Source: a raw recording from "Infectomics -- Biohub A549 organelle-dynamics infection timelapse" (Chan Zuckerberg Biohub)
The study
Live A549 human lung adenocarcinoma cells carrying fluorescent reporters were filmed on Mantis, a correlative label-free and light-sheet microscope, under three conditions: uninfected, dengue virus (MOI 5) and Zika virus (MOI 5), with 81 fields per condition, one well each. The collection was made to record cell and organelle dynamics during infection.

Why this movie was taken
It is one of the Zika fields (well B4), not chosen for what it shows; it may be uneventful. Left: fluorescence, green = CAAX-mScarlet (plasma membrane), magenta = H2B-IFP (nucleus). Right: label-free phase of the same field, one plane. No channel reports which cells are infected. There are 11 frames, 120 min apart, from 5 h to 25 h after infection (taking the archive's 'hours post perturbation' as the first frame), so faster events are missed. Scale 0.260 µm per pixel. Fluorescence is a projection that may not span the full cell depth, shown with gamma 0.7 and fixed contrast; the brightest parts can saturate. Bleaching, drift and focus are uncorrected. Fields of one well can overlap, so they are not independent replicates.

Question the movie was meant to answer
What, if anything, changes in the shape, membrane, nuclei, number and phase appearance of cells in a Zika-exposed well between 5 and 25 h, to be compared with uninfected and dengue fields?

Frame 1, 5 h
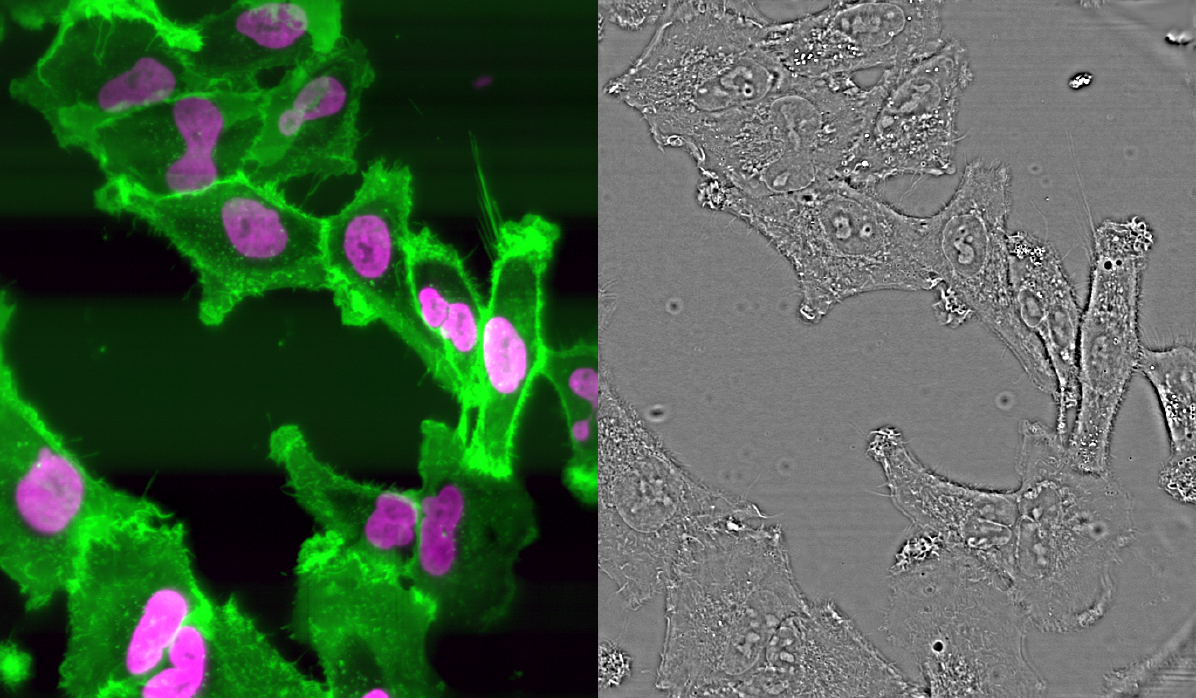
These A549 cells, a line derived from a human lung adenocarcinoma, grow as an adherent, loosely connected epithelium. Prenylated CAAX-mScarlet sits mainly on the inner face of the plasma membrane and outlines edges, contacts and folds, while H2B-IFP is built into chromatin. In other work, Zika enters by endocytosis, translates its RNA at the endoplasmic reticulum and replicates in pockets of that membrane beside the nucleus, with progeny release typically becoming substantial over roughly the next day. The series therefore asks whether cells that may have been infected change shape, stop dividing, develop perinuclear changes or die.

At 5 h the attached cells look viable: they are spread and in contact, with ample free substrate. Membrane piles into ruffles at their free corners, and thin straight fibres trail from one elongated cell, probably retraction fibres left where its edge withdrew. CAAX puncta inside several cells are probably endocytic vesicles or small surface folds. Nucleoli stand out in phase and exclude H2B, and no nucleus shows condensed mitotic chromosomes. A small refractile particle with faint H2B lies over bare substrate, probably the remains of a cell that died earlier, so some death precedes anything filmed here.

Several nuclei are dumbbell-shaped, lobed or paired. A549 cells are aneuploid, so this more likely reflects earlier division errors than a 5 h viral effect. Nothing here identifies an infected cell.

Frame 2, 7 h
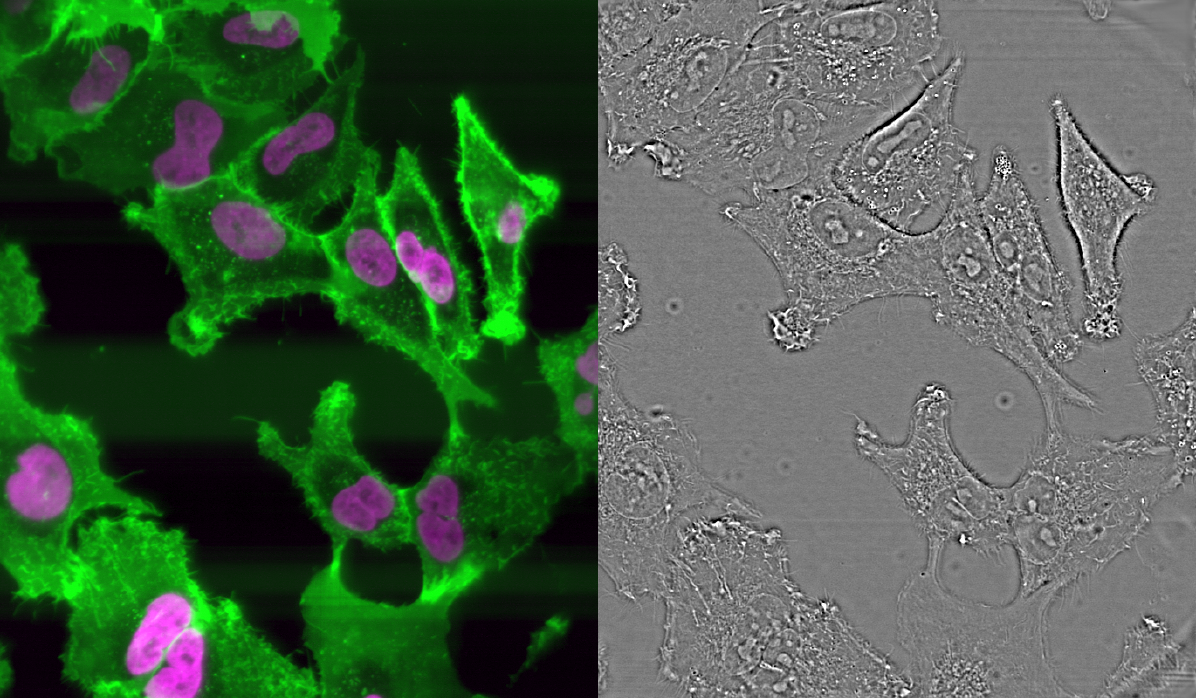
The cells are mainly migrating and rearranging contacts, as expected of loosely joined A549 cells with free substrate. The elongated cell beside the paired-nucleus cell appears to have pulled off its neighbours and become a spiky triangle, while a neighbour stays tethered to the lower group by a thin membrane strand. A gap has opened within that lower group, bordered by smooth concave edges. Such arcs probably form when actomyosin tension pulls the free edge inward between adhesions that still hold.

The triangular cell's nucleus is much smaller and dimmer than the large, bright one seen there at 5 h. It may have tilted or lie partly outside the projection, or this may be another cell; an unseen division is possible, but no sister is evident.

The dumbbell nuclei stay lobed but change outline, one with a broader waist, so they deform as the cells move. No mitosis, death or clear perinuclear change is visible, and motility alone does not indicate infection.

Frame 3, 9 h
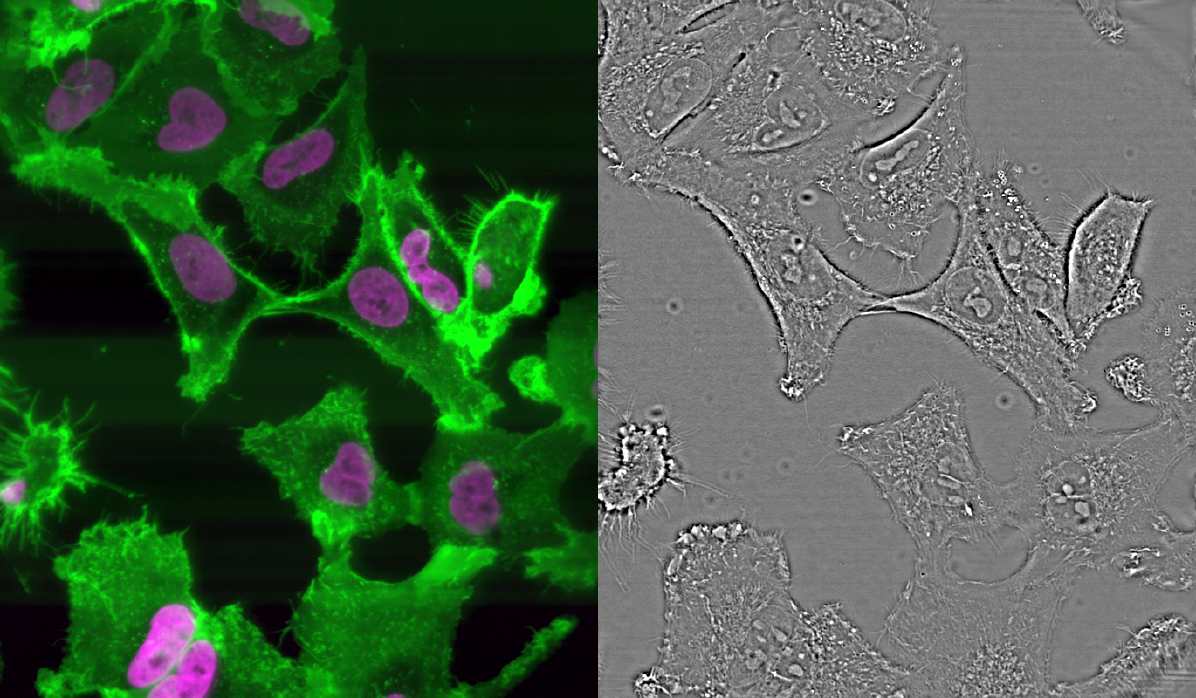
Actomyosin tension and protrusion are still remodelling the contacts. Two neighbouring cells have pulled apart until only a thin membrane bridge joins them, while the cell above, its nucleus now less waisted, advances a ruffled, spiky edge into the gap. The lower tether has been replaced by a broader contact, as expected if the upper cell protruded along it.

The triangular cell has shortened into a compact oval and touched the paired-nucleus cell again. Fine fibres along its margin are probably retraction fibres. Its small, dim nucleus persists, which makes a momentary tilt less likely but still allows partial sampling by the projection. In the paired-nucleus cell a small chromatin bud now sits between the two lobes, probably a micronucleus or nuclear bleb left by an earlier faulty division.

At the left edge, a compact cell ringed by spikes lies where a broad, spread cell was. If it is the same cell, it has retracted or rounded; mitotic rounding, detachment or death cannot be separated because its nucleus is cut off. A nearly isolated membrane mass without H2B, near the right-hand cells, may be a protrusion or shed fragment. None of this identifies infection.

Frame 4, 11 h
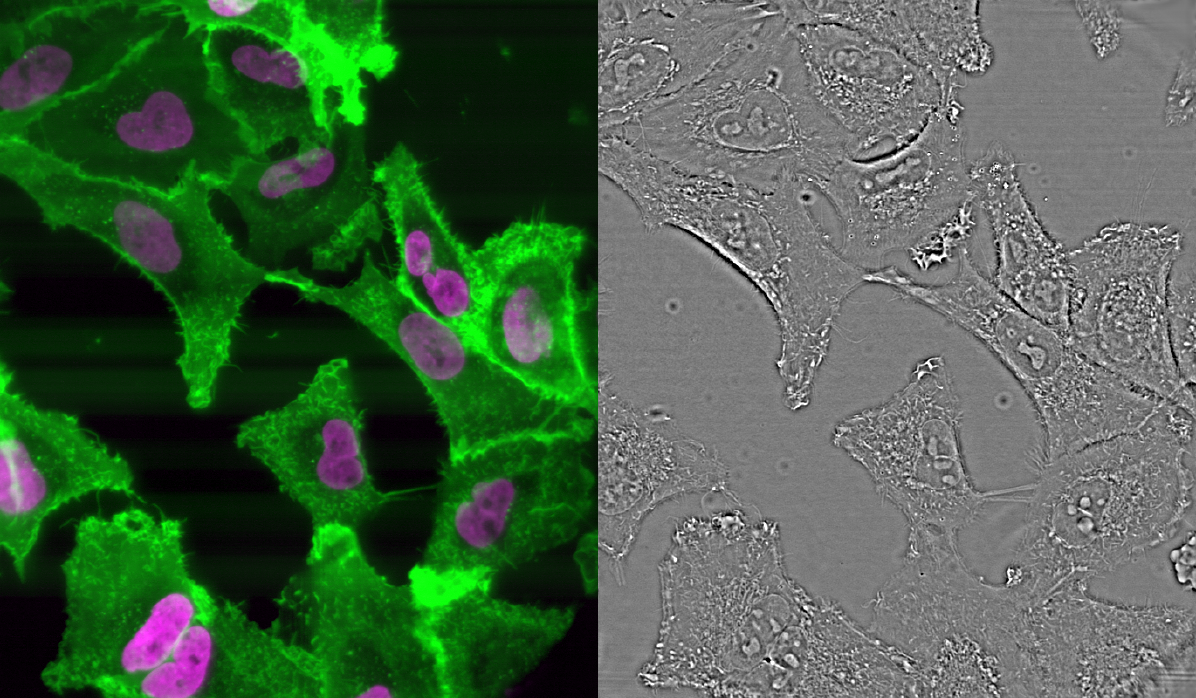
Rounded or compact cells are spreading again, so their earlier retraction looks reversible rather than like the start of death. The oval cell beside the paired-nucleus cell now has a wide ruffled margin, probably built by actin polymerisation and new adhesions. If it is the same cell, its full-sized nucleus favours partial sampling of a raised nucleus at 7 and 9 h over true shrinkage.

At the left edge, a spread cell replaces the spiky one. If it is the same cell, this argues against death. A membrane line crosses its H2B signal, which could be a fold or a boundary between two nuclei, so an unseen division remains possible.

Elsewhere, the bridged cell has lost its long upper arm and its nucleus has moved away from the bridge, which still holds. In the lower group, a cell-cell contact has parted to fine strands, opening the gap to free substrate. The paired nucleus keeps two unequal lobes with the small bud between them. A cluster of refractile blebs has appeared at the right border without visible H2B; it may be a blebbing margin or part of a dead cell cut off by the field. No mitotic figure or infection-specific change is visible.

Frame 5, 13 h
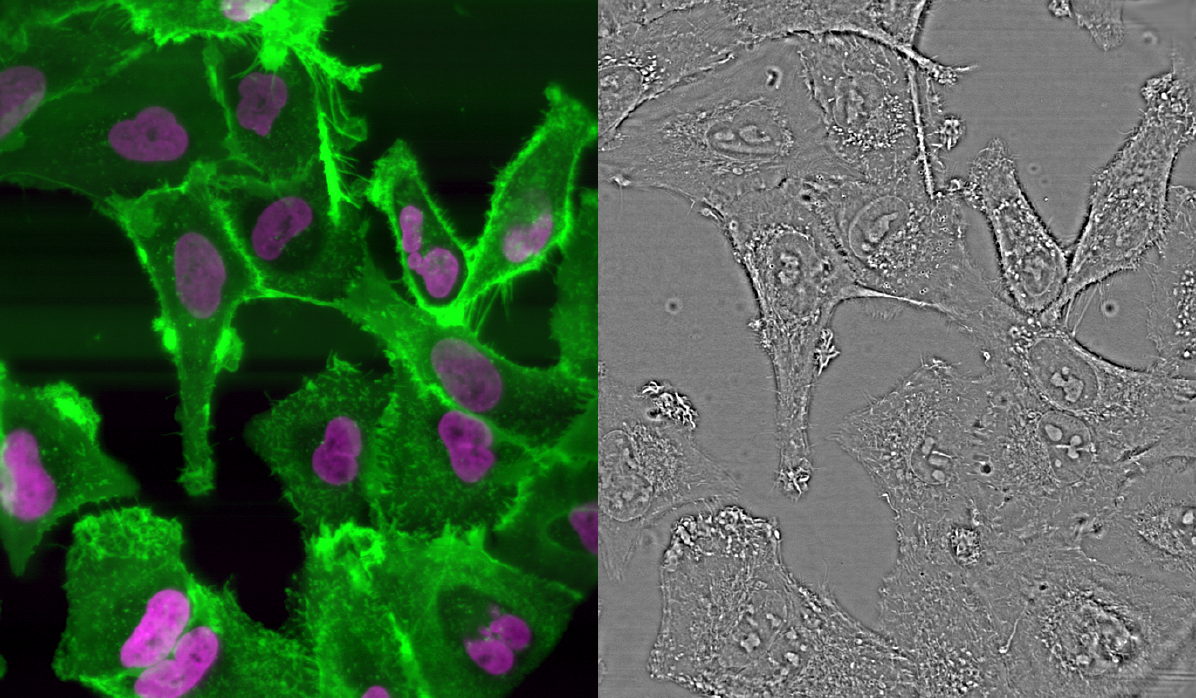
The cells are rebuilding contacts in some places while pulling apart in others, so adhesion turnover rather than progressive detachment still dominates. In the lower group, the dumbbell-nucleus cell and its right-hand neighbour have spread together into a broad seam, reversing the gap that opened by 11 h. The thin bridge above has become a taut, concave edge as the cell above closed the small hole beside it, probably by protruding along the bridge while actomyosin tension kept the rim curved.

The recently respread oval cell has narrowed again and left fine, probably retraction, fibres at its base. Its nucleus again looks small and patchy, consistent with partial sampling.

The bud between the paired lobes persists. At the left edge, the line across H2B has gone, favouring a membrane fold over a completed division.

A cell at lower right shows a multilobed nucleus surrounded by coarse phase texture. It may have moved into view, so vacuolation, viral remodelling or pre-existing abnormality cannot be separated. No mitosis or clear death is visible.

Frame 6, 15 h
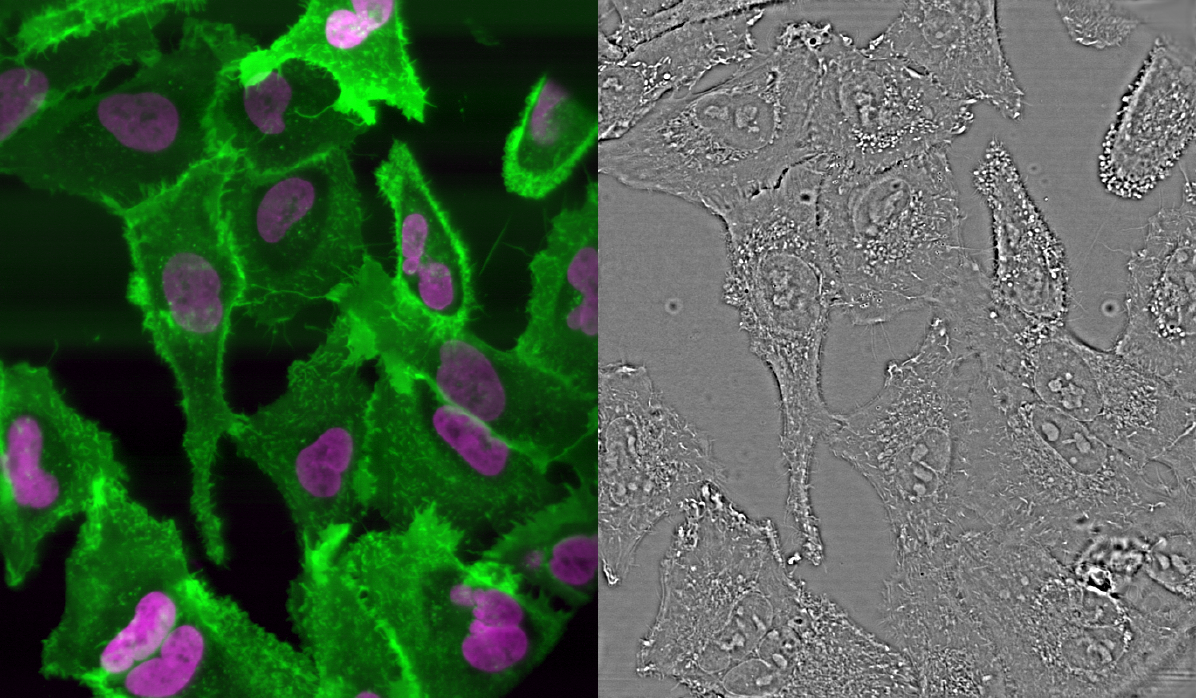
Cells are still exchanging contacts. The oval cell has pulled free of the paired-nucleus cell, moving away and leaving fine fibres on the bare substrate between them, probably retraction fibres from its former attachment. Its rounded end carries a thick, ruffled membrane rim, so detachment from a neighbour has not meant loss of an organised edge.

The taut bridge has given way to a thin strand and a spreading lamella from the cell above, suggesting that protrusion, perhaps with tension relief, replaced the arc. Below, the lower-group cell has reached the elongating tail of its neighbour and made a new contact. The bright upper cell has exchanged its long spike for a broad sheet.

At lower right, coarse, refractile material now lies beside the multilobed nucleus, along a membrane-rich border, rather than around it. A small, dim H2B speck lies within it, separate from the intact nuclei on either side, so it probably includes the remains of a dead cell or a shed nuclear fragment rather than vacuolated cytoplasm. The paired nucleus keeps its bud, and no mitosis or attached cell in the act of dying is visible.

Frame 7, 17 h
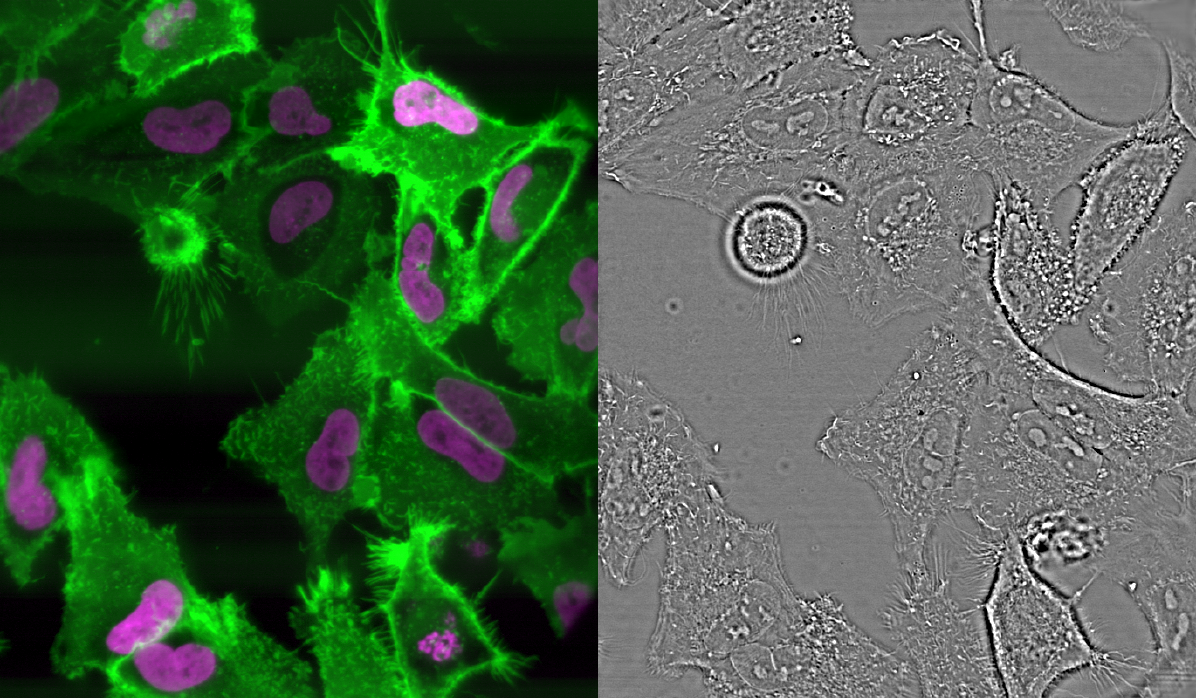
The cell with the long tail has probably rounded up: a nearly spherical cell now sits by its former upper body, and the tail and its contact with the lower group are gone. CAAX-rich fibres radiate over the ground it covered, probably retraction fibres still tied to old adhesions. This suggests active rounding, most likely for mitosis, but its H2B is not visible, probably because the chromosomes lie outside the projection. Early death or detachment remains possible, though no blebbing is evident.

At lower right, the multilobed nucleus is gone. A contracted, spiky cell there has small, clumped H2B, which could mean condensing chromatin, a dying nucleus or partial sampling of a raised one. Next to it, the refractile mass carries faint H2B, so it may include remains of a dead cell, but neither fate is established.

Elsewhere, the bright upper cell has advanced to touch the paired-nucleus cell, and the oval cell has regained contact with both. Motility persists, and nothing specifically indicates Zika.

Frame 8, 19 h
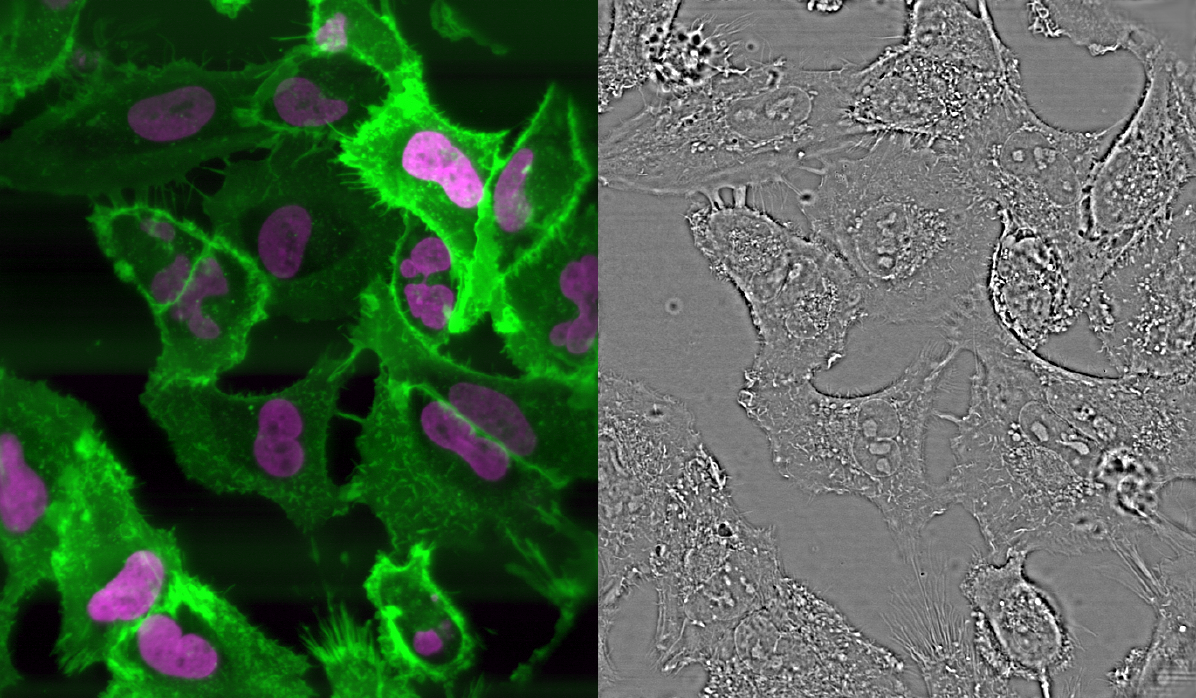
The rounded cell has respread, and most likely it divided. Where the sphere sat, a compact pair now lies with a membrane line crossing its H2B and two domed bodies in phase, as expected of new daughters flattening after cytokinesis. This favours mitosis over death at 17 h, although anaphase fell between frames and a fold across one multilobed cell remains possible. The H2B is dim and irregular, with a small separate piece, suggesting nuclei reforming after imperfect segregation, a common fault in aneuploid lines.

The dumbbell-nucleus cell has spread toward this pair and joined it, while its broad seam with the right-hand neighbour has parted to strands. The paired-nucleus cell has compacted, and its lobes are now separated by small buds; contraction or a tilted view could contribute.

The spiky lower-right cell has shrunk to an oval with small, compact H2B, so its fate is still unclear. The refractile mass has shifted onto its neighbours, favouring loosely attached debris, and similar material with faint H2B appears at upper left. None of this identifies Zika.

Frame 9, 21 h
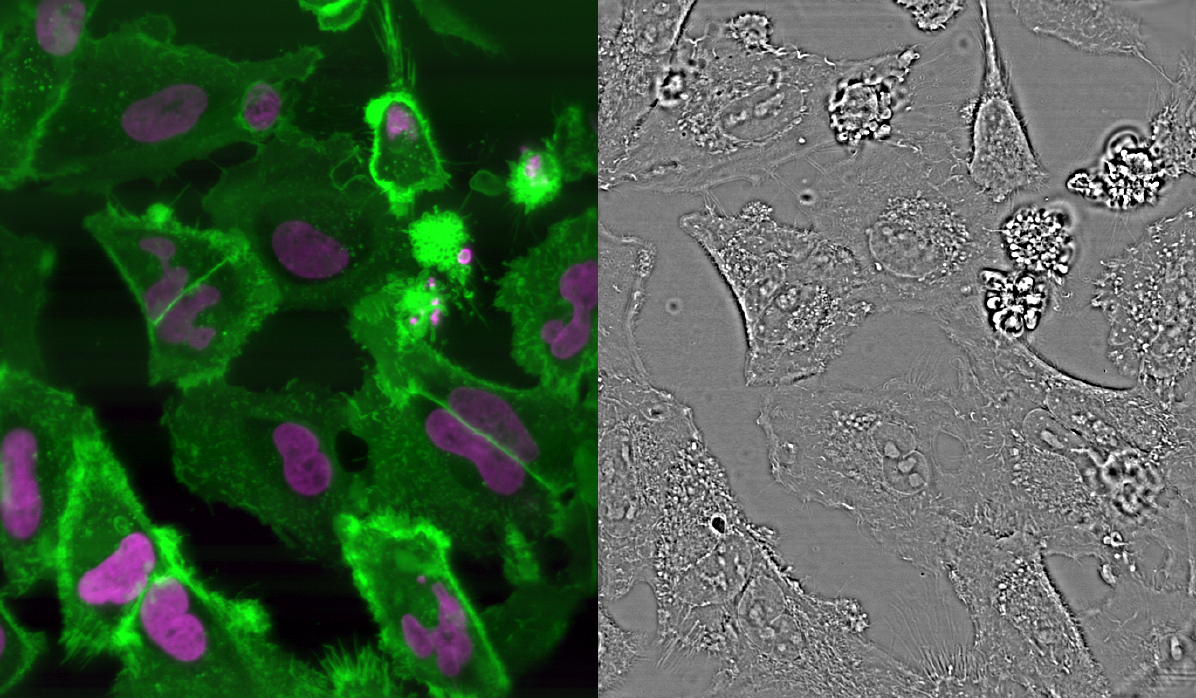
Attached cells collapse into apoptotic bodies within view for the first time, although DNA-bearing debris was already present. Where the bright upper cell, the oval cell and the paired-nucleus cell met, three shrunken, intensely blebbing bodies lie: one holds a scatter of bright H2B beads, one a single bead at its edge and one a clumped remnant. Blebbing with condensed, broken chromatin fits apoptosis, in which caspases activate actomyosin and dismantle the nucleus. The oval and paired-nucleus cells match two bodies by position. The bright upper cell is the likeliest source of the third, but that body captures only a small fraction of its H2B, and a teardrop-shaped, CAAX-rich cell trailing fibres now lies just above, so this assignment is less certain. All collapsed within 2 h, so their order is lost; the paired-nucleus cell's compaction at 19 h may have been an early stage. A fourth, weakly labelled cell is probably dying too: its nucleus has shrunk from about 170 to 75 µm² and rounded, among coarse refractile globules, and its cytoplasm has withdrawn.

At lower right, the oval cell has apparently respread with a large multilobed, horseshoe-like nucleus, which argues that its small H2B was not death. The likely daughter pair remains attached, still with irregular nuclei, one drawn out into a thin chromatin neck.

Zika can kill A549 cells by apoptosis, but with an epidemic strain none was detected at 24 h, while an African-lineage virus affected about 10% of infected cells by then [PMC6912272]. This clustered death could therefore be viral, but light damage or baseline death remain possible. Other neighbours stay spread, with intact nuclei.

